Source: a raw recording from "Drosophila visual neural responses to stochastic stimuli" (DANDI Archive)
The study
The authors imaged neurons of the motion-detection circuit in the optic lobe of living fruit flies viewing visual stimuli, and altered ion channel expression in single cell types to ask how the timing of excitatory and inhibitory inputs sets the speed tuning of motion detection.

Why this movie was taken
It is one of many recordings comparing manipulated and control flies. By its label (T4T5_GC6f_Mi1) this female is a genetic control: Mi1 driver, no manipulation. Direction-selective T4 (light edges) and T5 (dark edges) neurons carry GCaMP6f, brighter as calcium rises. Two-photon, 930 nm excitation. Left: fluorescence, fixed contrast. Right: dF/F against each pixel's 25th percentile in this clip, linear from -52.3% (black) to +401.4% (white), dim pixels damped. The clip covers 0 to 59.69 s, the first 780 of 11199 raw frames, 4 averaged per frame (about 0.31 s), using the stated 13 Hz; the series header says 3 Hz, taken to be an error. Smoothed by 1 px, enlarged 2x; scale not recorded. Frames appear already motion-corrected, so black margins and jumps can occur; 9 raw frames were moved back. Stimulus content and times are not stored; horizontal stripes or uniform flicker are probably stray light. The view may be rotated or mirrored. Chosen without regard to content, so it may be uneventful.

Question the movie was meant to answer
Does calcium in T4 and T5 neurons of this control fly change during the visual session, and if so where and when?

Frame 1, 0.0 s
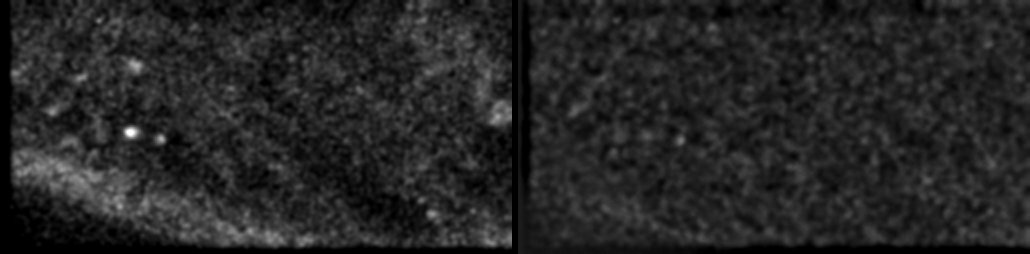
T4 and T5 are the first strongly direction-selective neurons in the fly's motion pathway. From other work, T4 dendrites in the medulla compare light-edge signals from neighbouring points in visual space, with Mi1 supplying fast excitation and cells such as Mi4, Mi9 and CT1 supplying offset inhibition. T5 does the equivalent for dark edges in the lobula. Both send axons to the lobula plate, where four layers each represent one direction of motion. The relative timing of excitation and inhibition should set which speeds drive them best. The study shifts that timing by altering channels in one input type. This fly carries the Mi1 driver without the manipulation, so its T4 and T5 responses provide a reference.

At the start these neurons are mostly near resting calcium: dF/F is low and grainy throughout, with no group of processes clearly active. Resting GCaMP6f shows a diffuse band along one edge, probably neuropil, and a few compact spots, possibly axon terminals or neurite cross-sections. The brightest spot has no matching strong dF/F, so it more likely reflects high baseline indicator or calcium than a response. Lobula plate layers cannot be identified, and T4 cannot be separated from T5, which share the indicator.

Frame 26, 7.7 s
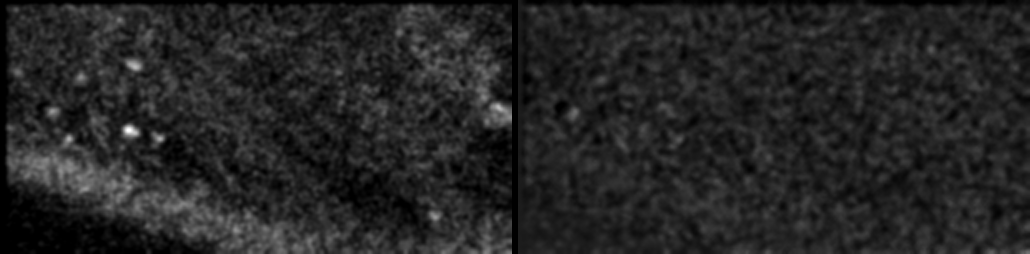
T4 and T5 stay near resting calcium through these first eight seconds: dF/F remains low and grainy, with no travelling activity. The exception is a single frame at 0.3 s, when the end of the band nearest the resting spots is roughly a third brighter before settling back. This could be a brief response as the display or scan starts, but the tissue shifts slightly at the same moment. The quiet that follows fits what is known from other work, that these cells respond weakly unless an edge of the right contrast moves in their preferred direction. It could equally mean that no effective stimulus was shown, or that these processes view another part of visual space.

Otherwise only the compact spots vary. Several near the brightest spot strengthen together by 0.3 s, with clear dF/F in one or two, then wax and wane and are dimmer by 7.7 s. Small calcium fluctuations in individual neurites are possible. However, spots changing together, and one with paired bright and dark dF/F at 7.7 s, point to small brain or focus shifts, so I would not call this a response.

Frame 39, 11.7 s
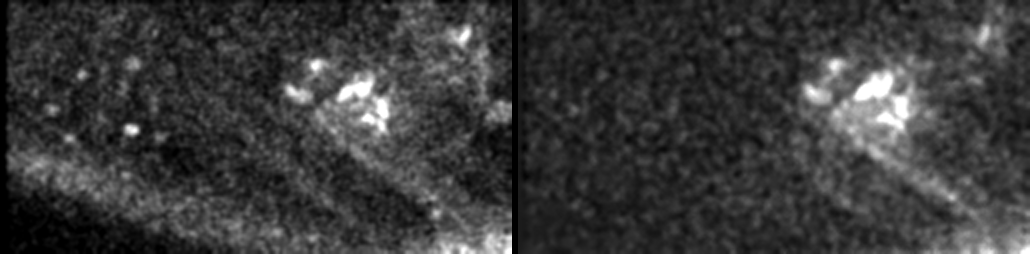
A subset of T4 and T5 neurites now responds strongly, the first clear calcium rise in this clip. At 11.1 s only a faint streak near the far corner, away from the resting spots, stands above the noise. By 11.4 s the streak and a small branched cluster beyond its inner end are bright, and by 11.7 s the cluster has spread, with parts near or above the roughly 400% display limit, and neuropil in the corner of the band has joined. The spots bright at rest stay in place with little dF/F, which argues against brain movement or stray light.

Such a fast, confined rise suggests synaptic drive opening calcium channels in cells that share a receptive field or preferred direction. The clumps may be axon terminals or dendrites, and the streak a lobula plate layer or neurite bundle. The streak leading, then cluster and neuropil, could reflect an edge entering the retinotopic map. Stimulus times are not stored, but other flies in this dataset start responding within about a second of the same moment, so a shared visual stimulus is likelier than spontaneous activity.

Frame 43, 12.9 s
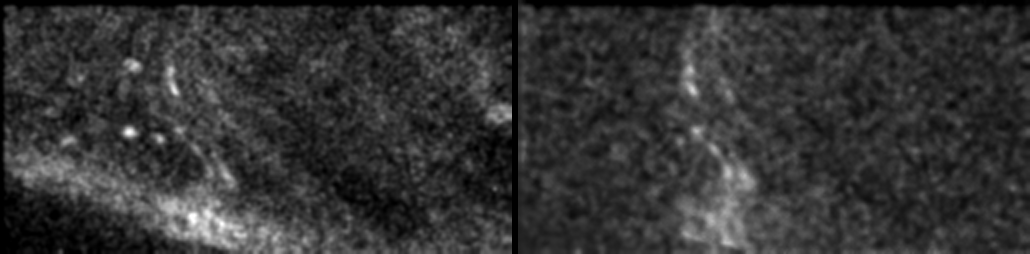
The T4/T5 response travels across the tissue, with each set of neurites calcium-loaded for only a few tenths of a second. The active patch in the diffuse neuropil band moves from the far corner toward the spots bright at rest. Above it, successive roughly parallel neurite bundles light up in the same order, strongest around 12.3 s. The compact cluster also shifts to new processes, fades by 12.3 s and is nearly gone by 12.6 s. The resting spots stay put, so calcium is rising in successive cells rather than the tissue moving.

This supports the guess of an edge crossing the retinotopic map, exciting neighbouring columns in turn, though stimulus timing is unknown. Quick recovery suggests brief drive followed by calcium clearance. The sideways succession of streaks makes columnar neurite bundles likelier than the lobula plate layer I suggested. The band could hold their dendrites and the cluster their terminals, but neither is identified. By 12.9 s the response is weaker, split among thin neurites and the band.

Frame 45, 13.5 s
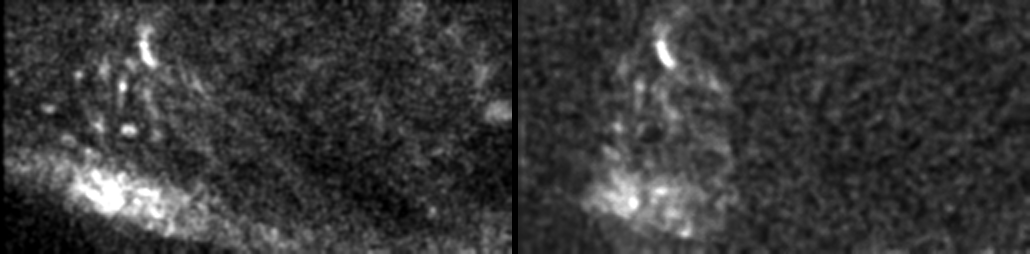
The T4/T5 response keeps travelling and strengthens again, so the weakening at 12.9 s was a lull rather than its end. Active neuropil in the band advances further the same way, reaching the stretch beneath the spots bright at rest by 13.5 s, where fluorescence and dF/F are much stronger than at 12.9 s. The neurites just above the band that were active at 12.9 s fade, while thin processes among the resting spots and a new, intensely bright neurite segment farther from the band switch on.

The brightest resting spot stays in place, so new cells are being recruited. Its dF/F is slightly dark, but a small focus or position change could explain that.

The front moves faster than the trailing edge, so the active patch widens. Lingering calcium or slow indicator decay behind the front probably contributes. The surge may reflect stronger synaptic drive, or simply more responsive neurites lying in the imaging plane. The ordered sequence still favours an edge crossing neighbouring columns; tissue beyond the wave's starting side is quiet again.

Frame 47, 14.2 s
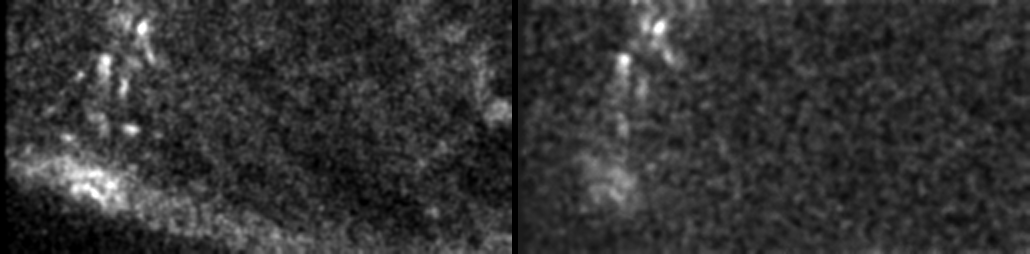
The T4/T5 wave stops advancing and dies away. In the band, the trailing neuropil recovers first: it is nearly quiet by 13.8 s, leaving only the stretch beneath the resting spots strongly active. That patch then fades in place by 14.2 s, and the resting band beyond it never clearly lights up. The widening noted at 13.5 s has therefore reversed. The drop within one or two frames suggests synaptic drive has ended and calcium is being cleared. The edge may have stopped or left the display, or the cells beyond may view space off the screen.

Neurites farther from the band stay active longer. One thin process among the resting spots brightens at 13.8 s and persists at 14.2 s, while the intense segment lengthens, then dims except near its outer end. Higher peaks or slower clearance could explain this lag. The remaining active neurites line up above the fading patch, supporting columnar fibres linking band and cluster, though continuity is unproven.

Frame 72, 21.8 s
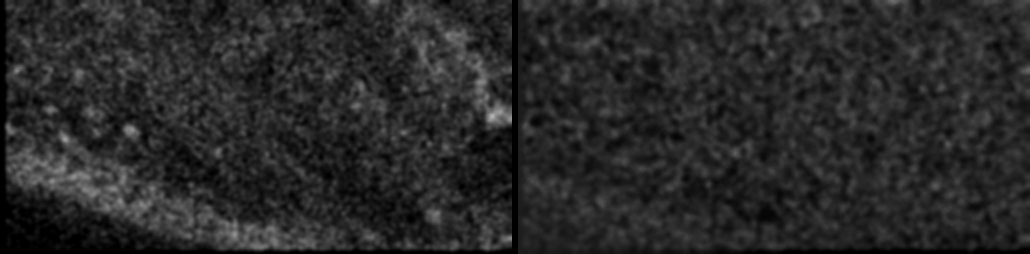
T4 and T5 return to rest after the wave and mostly stay there. By 14.8 s the patch of band beneath the resting spots has fallen back to its diffuse baseline. The later-lasting neurites and intense segment farther out have also lost their dF/F, so their lag amounted to about half a second. Such complete recovery suggests the drive ended and calcium was pumped out or buffered, with no sustained activity or second wave up to 21.8 s. The fly may be viewing a blank or ineffective stimulus, or motion outside these cells' preferred direction or field.

There are two possible exceptions. A short process near the field's border, beyond the resting spots, brightens in fluorescence and dF/F at 14.8 to 15.4 s, just after the wave stops. A short neurite at the edge opposite the band does so at 19.4 s and is back to rest by 20.6 s. Each could be a brief response in a single process, but neither the band nor its neighbours join in. The resting spots still flicker without matching dF/F, including the brightest, dim again at 21.8 s, so small focus shifts remain likely.

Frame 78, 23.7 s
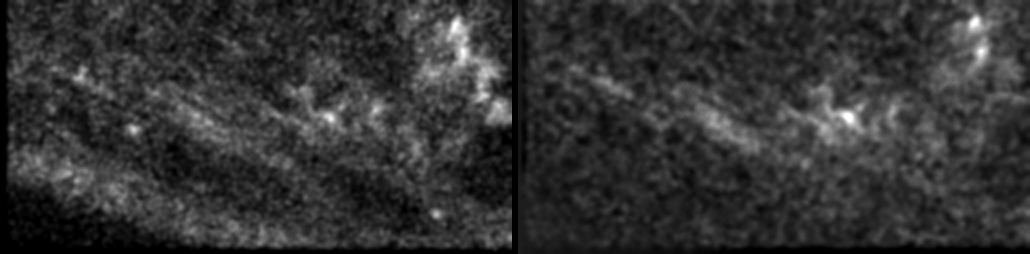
A second T4/T5 response begins, recruiting different neurites from the first wave, while the diffuse band stays near rest. One compact process beside the bright resting spot at the tissue edge opposite the band's bright end shows faint dF/F from 22.5 s. It brightens clearly at 23.1 s along with a thin streak deeper in the tissue, and by 23.4 s several clumps are strongly calcium-loaded.

By 23.7 s those clumps have dimmed, others farther from the band have switched on, and the active streaks have shifted the same way and broadened. The resting spots hold position, so activity is passing between cells rather than the brain moving.

This again fits an edge crossing neighbouring columns. The changed location and course might reflect another motion direction or contrast polarity recruiting other T4/T5 subtypes, or another region of visual space. Because the streaks move with the response, columnar bundles remain likelier than fixed lobula plate layers. The quiet band weakens my idea that it holds the dendrites supplying all the active clumps.

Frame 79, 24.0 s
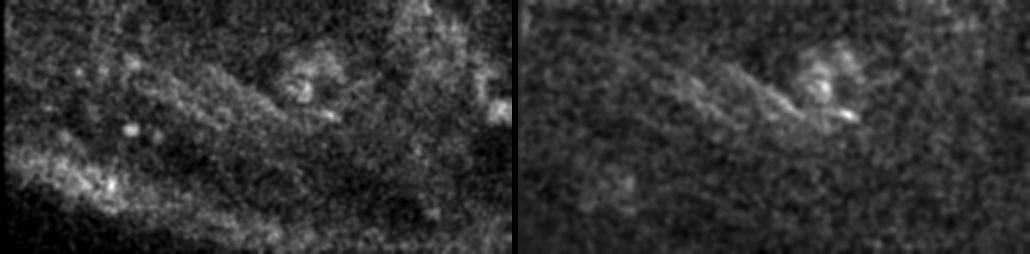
The second T4/T5 response keeps passing to new neurites, with most processes calcium-loaded for less than a second. The clumps farthest from the band, strongly active at 23.7 s, have returned nearly to baseline. Nearer the middle of the tissue, the most intense clump has shrunk to a short, still-bright segment, while a looped group of processes just outward of it has switched on. The neighbouring streaks are again replaced by parallel ones slightly farther along in the same direction, and the resting spots hold still. The streaks thus support sequential recruitment of columnar bundles, probably by a moving edge, while the clumps follow a less simple order.

The looped group could be terminal branches, some threading through the imaging plane, but its identity is unproven.

The band now joins weakly. Its stretch beneath the resting spots, where the first wave ended, is about a third brighter in fluorescence than a moment before, while the stretch next to it hardly changes, so this is more than noise. It qualifies my description of the band as quiet.

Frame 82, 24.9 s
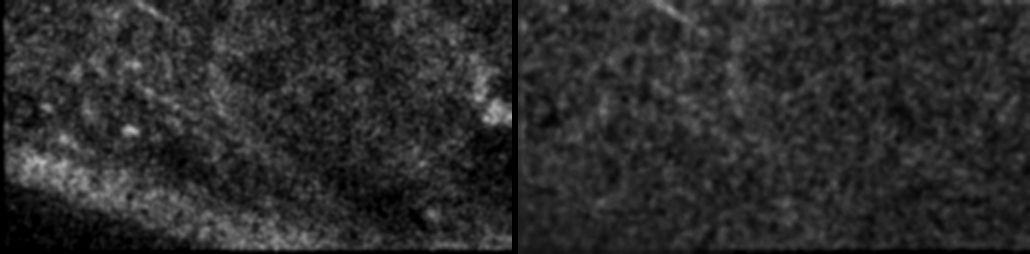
The second T4/T5 response collapses almost everywhere, leaving a small remnant that keeps moving away from the band. By 24.3 s the looped processes have lost nearly two thirds of their dF/F in one frame, and the intense segment and parallel streaks have gone. A short neurite bundle farther from the band is active instead. By 24.6 s it too has quieted, and a thin neurite farther out, at the tissue edge, carries the clearest dF/F and still glows at 24.9 s. This outward succession continues the earlier order and fits an edge moving on past these columns.

Synaptic drive has probably ended for most cells, followed by calcium clearance. The looped group falls only a little faster than the first wave's cluster did, and GCaMP6f itself releases calcium with a half-time near 0.3 s at 20 °C [PMC5138832], so no focus change is needed to explain it.

The band outlasts them: its stretch beneath the resting spots stays about a quarter to a third brighter than at rest through 24.6 s, without spreading along the band, and recovers by 24.9 s. The band therefore took part, but weakly and in one place.

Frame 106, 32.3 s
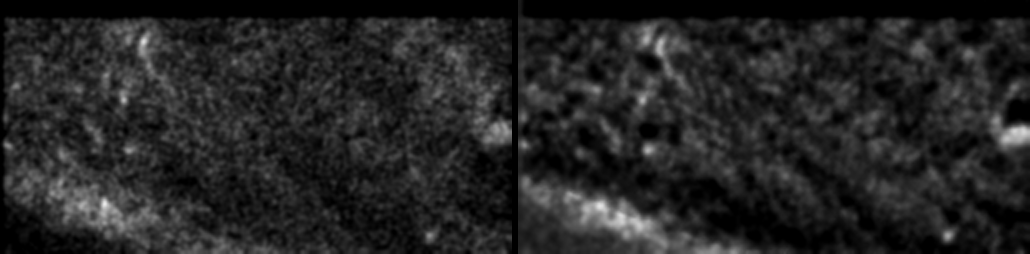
T4 and T5 settle back to resting calcium after the second response. At 26.2 s one compact process above the band and a short neurite at the far tissue edge still show faint dF/F. By 27.4 s these are gone, and dF/F stays flat and grainy through 31.7 s. The brightening of the resting spot near the band at 31.1 s has no matching dF/F, so it need not be a response.

The brain then probably moves. At 32.0 s the resting spots near the band dim sharply, as if the imaging plane had shifted in depth. The apparent band-wide activation at 32.3 s is mostly not calcium: band and resting spots sit displaced together, leaving dark dF/F where the spots used to be and bright dF/F where they now lie. The blank margin is as wide as the displacement, so motion correction probably misplaced this frame.

One forked neurite near the tissue edge opposite the band, with a streak running inward, is also bright in fluorescence and was not visible at 31.1 s. A third response may be starting there, but a well-aligned frame is needed to confirm it.

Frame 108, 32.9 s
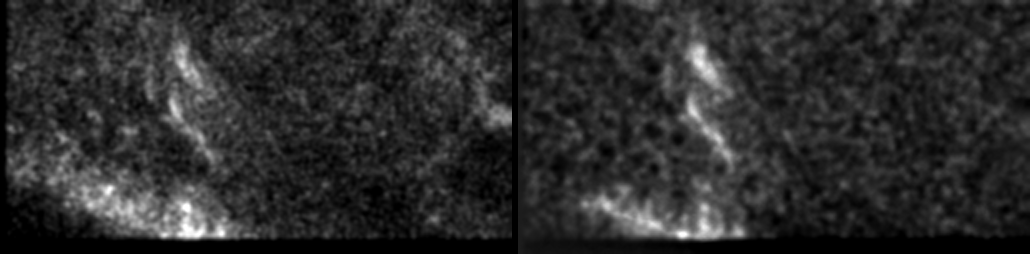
A third T4/T5 response is confirmed, and this one recruits the band strongly. At 32.6 s the frame is still displaced as at 32.3 s, so its dF/F is exaggerated. But the neuropil beneath the resting spots is far brighter in fluorescence between these two equally displaced frames, so calcium has risen there. At 32.9 s, with the tissue back in register, that stretch has mostly dimmed and clumps farther toward the band's dimmer end are active, a move much larger than the realignment. The resting spots near the band are still much dimmer than usual, so the plane is probably shifted in depth, and exactly which neurites it cuts is less certain.

The forked neurite at the tissue edge has meanwhile faded, and longer neurites deeper in have switched on. After allowing for the displacement, the thin lower streak is the same process brightening over two frames, whereas above it activity passes to a neighbouring process.

Such an ordered handover again fits an edge crossing columns. The band and streaks responding together revives the idea that they are linked parts of the same columnar cells, though continuity remains unproven.

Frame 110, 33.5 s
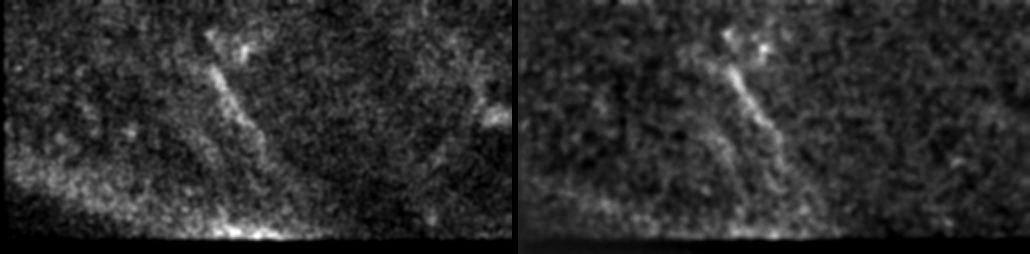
The third T4/T5 response keeps passing to neighbouring cells, and the linked activity of band and neurites becomes clearer. In the band, the clumps active at 32.9 s largely fade by 33.2 s, and calcium rises in neuropil farther along in the same direction, advancing again by 33.5 s. Neurites above it follow this order. The upper process active at 32.9 s dims while the next, roughly parallel one switches on at 33.2 s, then is bright along more of its length at 33.5 s. The lower neurite is brightest near its inner end at 33.2 s, then weakens. The resting spot at the tissue edge stays put, so sideways movement is not the cause. The spots nearer the band are still dim, so a depth shift may affect which neurites are seen, but it would not produce this steady order.

At 33.5 s the long neurite joins compact clumps at its outer end, possibly terminal branches, and fainter threads run from it almost to the active band. This is the best support yet for columnar fibres connecting the two, though overlapping cells could look alike. The band's fluorescence remains strong but its dF/F is modest, perhaps partly because dim-baseline pixels are damped.

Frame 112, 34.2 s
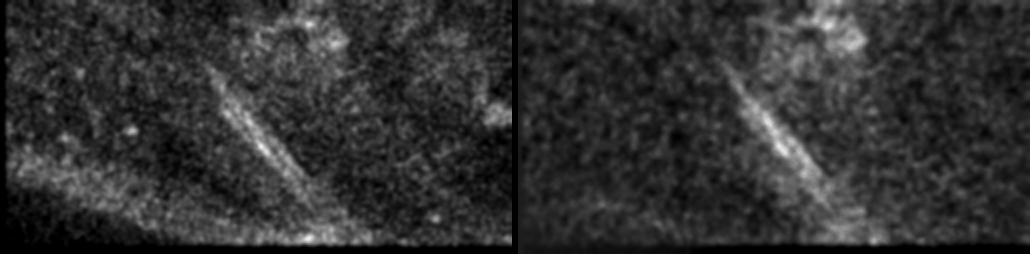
The third T4/T5 response keeps advancing, with band, fibres and outer clumps still moving the same way together. Active neuropil in the band reaches new territory at 33.8 s and again at 34.2 s as the stretch bright at 33.5 s recovers. The clumps at 33.5 s give way to a broader, looped group farther along. Parallel strands appear in the fibre bundle, so several neighbouring cells are probably active at once. Its brightest part shifts toward the band while the outer part fades, and resting spots hold still.

The response is retracing the first wave's path in reverse: the pattern at 33.8 s closely matches that at 12.6 s, and 34.2 s matches 12.3 s. This strengthens the case for edges recruiting neighbouring columns whose processes span both regions, here from the opposite direction.

The bundle's band end moves on while its outer end hardly shifts, so successive fibres may fan out from a shared tract; a chiasm between neuropils is one possibility. The clumps now lie well clear of that outer end, so the direct join I described at 33.5 s looks less secure: the link may leave the imaging plane, or the clumps may belong to other cells.

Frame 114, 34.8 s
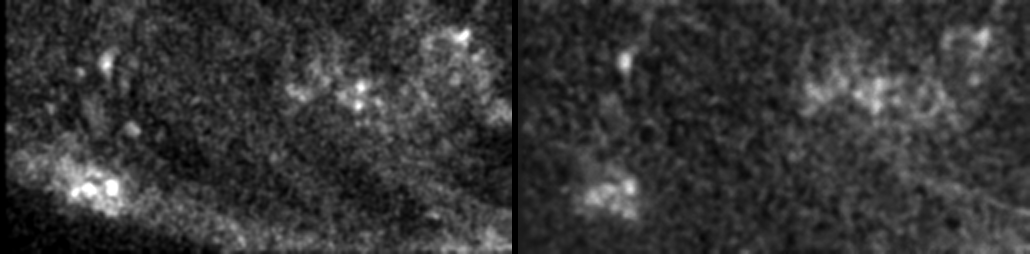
A new round of T4/T5 activity begins where the third response started, before the first round has left the tissue. At 34.5 s active neuropil in the band has moved on toward its dimmer end and the fibre bundle is fading, while the outer clumps surge into a broad, intense cluster. By 34.8 s that bundle is quiet and the cluster much weaker, with activity passing to clumps farther along and a thin new fibre nearer the band's dimmer end.

Meanwhile the band beneath the resting spots, faintly active at 34.5 s, is strongly calcium-loaded again, and a compact neurite near the opposite tissue edge has switched on. The resting spots have barely moved, so realignment cannot explain this.

Both sites recall the start at 32.3 to 32.6 s, about 2.2 s earlier. That suggests a repeating pattern, such as successive bars or a drifting grating, with a second edge entering the same columns, though stimulus timing is unknown. A separate object is also possible.

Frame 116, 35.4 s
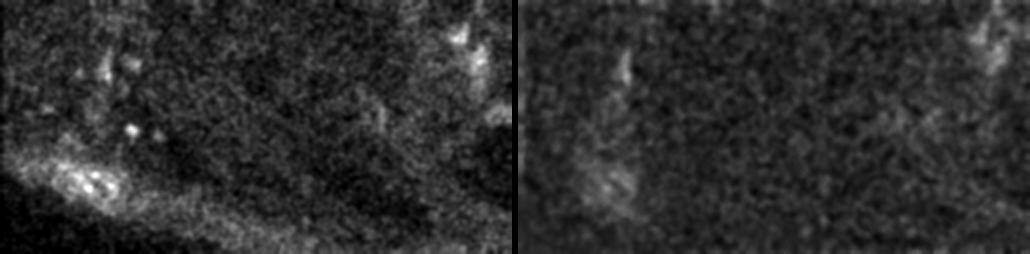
The T4/T5 response winds down at every active site, and the new round does not travel. The first round finishes its course at 35.1 s: the outer cluster shrinks to a small group while clumps farther along, near the tissue edge, surge. By 35.4 s the small group is almost at baseline, the edge clumps are dimming and the thin fibre has nearly gone.

The band beneath the resting spots stays strongly calcium-loaded at 35.1 s, then fades in place by 35.4 s. The compact neurite above it becomes a thin streak, with a faint thread reaching toward the band, modest further support for a columnar link.

This resembles the end of the first wave at 14.2 s. Near-simultaneous decline of widely separated cells suggests that the stimulus stopped or lost effectiveness, followed by calcium clearance. The stationary patch weakens my suggestion at 34.8 s of a repeating pattern, although a second edge cut off at entry remains possible.

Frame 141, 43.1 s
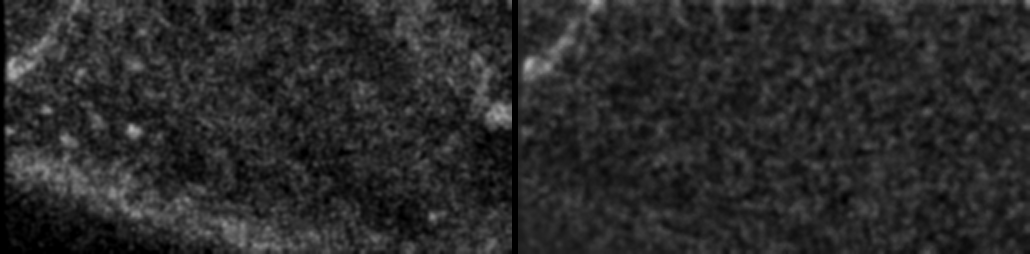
T4 and T5 return to rest within about a second and mostly stay there. By 36.6 s the patch of band beneath the resting spots, the streak above it and the edge clumps have all lost their dF/F, as after the first two responses. No further round follows, which weakens the repeating-pattern idea again. The three responses began near 11, 22.5 and 32.3 s, and other flies in this dataset respond close to the same times, so brief stimuli separated by blank periods are a reasonable guess.

The exception is a slender process away from the band, near the field's border, close to the one that flickered at 15.1 s. It appears as a short segment at 38.8 s, weakens by 40.0 to 40.6 s, then brightens and lengthens gradually from 40.9 s to a maximum at 43.1 s. Calcium may be rising in one neurite, but no activity passes to neighbours, and a climb lasting two seconds is unlike the brief loading of cells in the travelling responses. A slow change of focus bringing the process into the plane is possible, but the resting spots do not brighten or fade in step with it, so neither reading is favoured.

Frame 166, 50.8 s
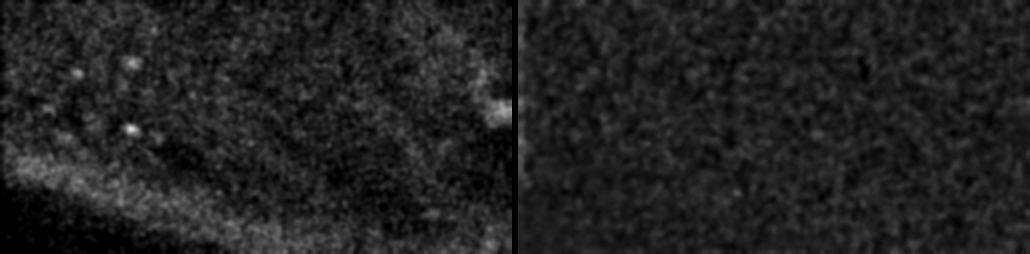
T4 and T5 give a fourth response, and it travels, in the opposite direction to the second. From 45.8 to 46.2 s faint fibres near the tissue edge opposite the band become active. By 46.5 s parallel fibres nearer the band are calcium-loaded, and at 46.8 s spaced fibres are active together with clumps away from the resting spots. By 47.1 s a fibre closer still to the band leads, and the clumps at the far tissue edge are at their brightest. At 47.4 s only the outermost clump and short neurites near it remain, and by 47.7 s nearly all is at rest, with one thin fibre lingering faintly to about 49.2 s.

The order mirrors the second response: 46.5, 46.8, 47.1 and 47.4 s resemble 24.3, 24.0, 23.7 and 23.4 s. The likeliest cause is an edge crossing the same columns the other way, perhaps driving T4/T5 subtypes of the opposite preference. The resting spots shift only slightly, so movement does not explain it. The band stays near rest, so fibres can be active without it. Other flies in this dataset also respond at about 45 to 47 s, so this timing probably follows the stimulus.

The hooked process fades unevenly between 43.4 and 45.8 s.

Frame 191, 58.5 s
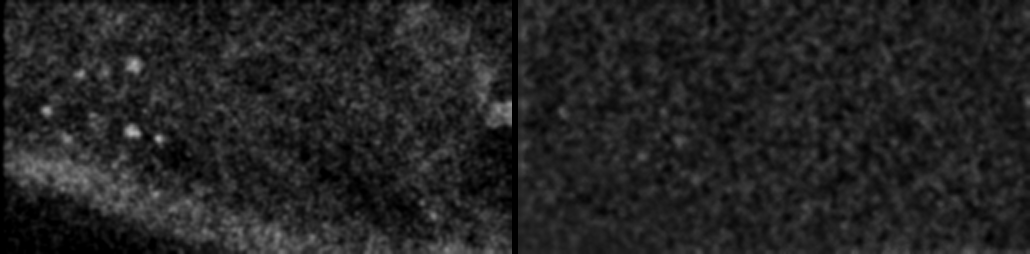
T4 and T5 stay at resting calcium from 50.8 to 58.5 s: dF/F remains low and grainy in the band, fibres and outer clumps alike, and the band keeps its diffuse baseline brightness. The cells therefore recovered fully from the fourth response and show no ongoing activity, as expected if they need an effective moving edge to drive them. Whether the screen was blank or showed an ineffective stimulus is unknown. No brief response in a group of neurites stands out anywhere in this interval.

The resting spots again sharpen and fade, several standing out at 53.2 and 58.5 s, with at most faint dF/F. Small focus shifts remain the likeliest cause.

Over the clip, then, calcium in this control fly rises in brief episodes from about 11, 22.5, 32.3 and 45.8 s. All four pass between neighbouring neurites, and all end in a return to rest.

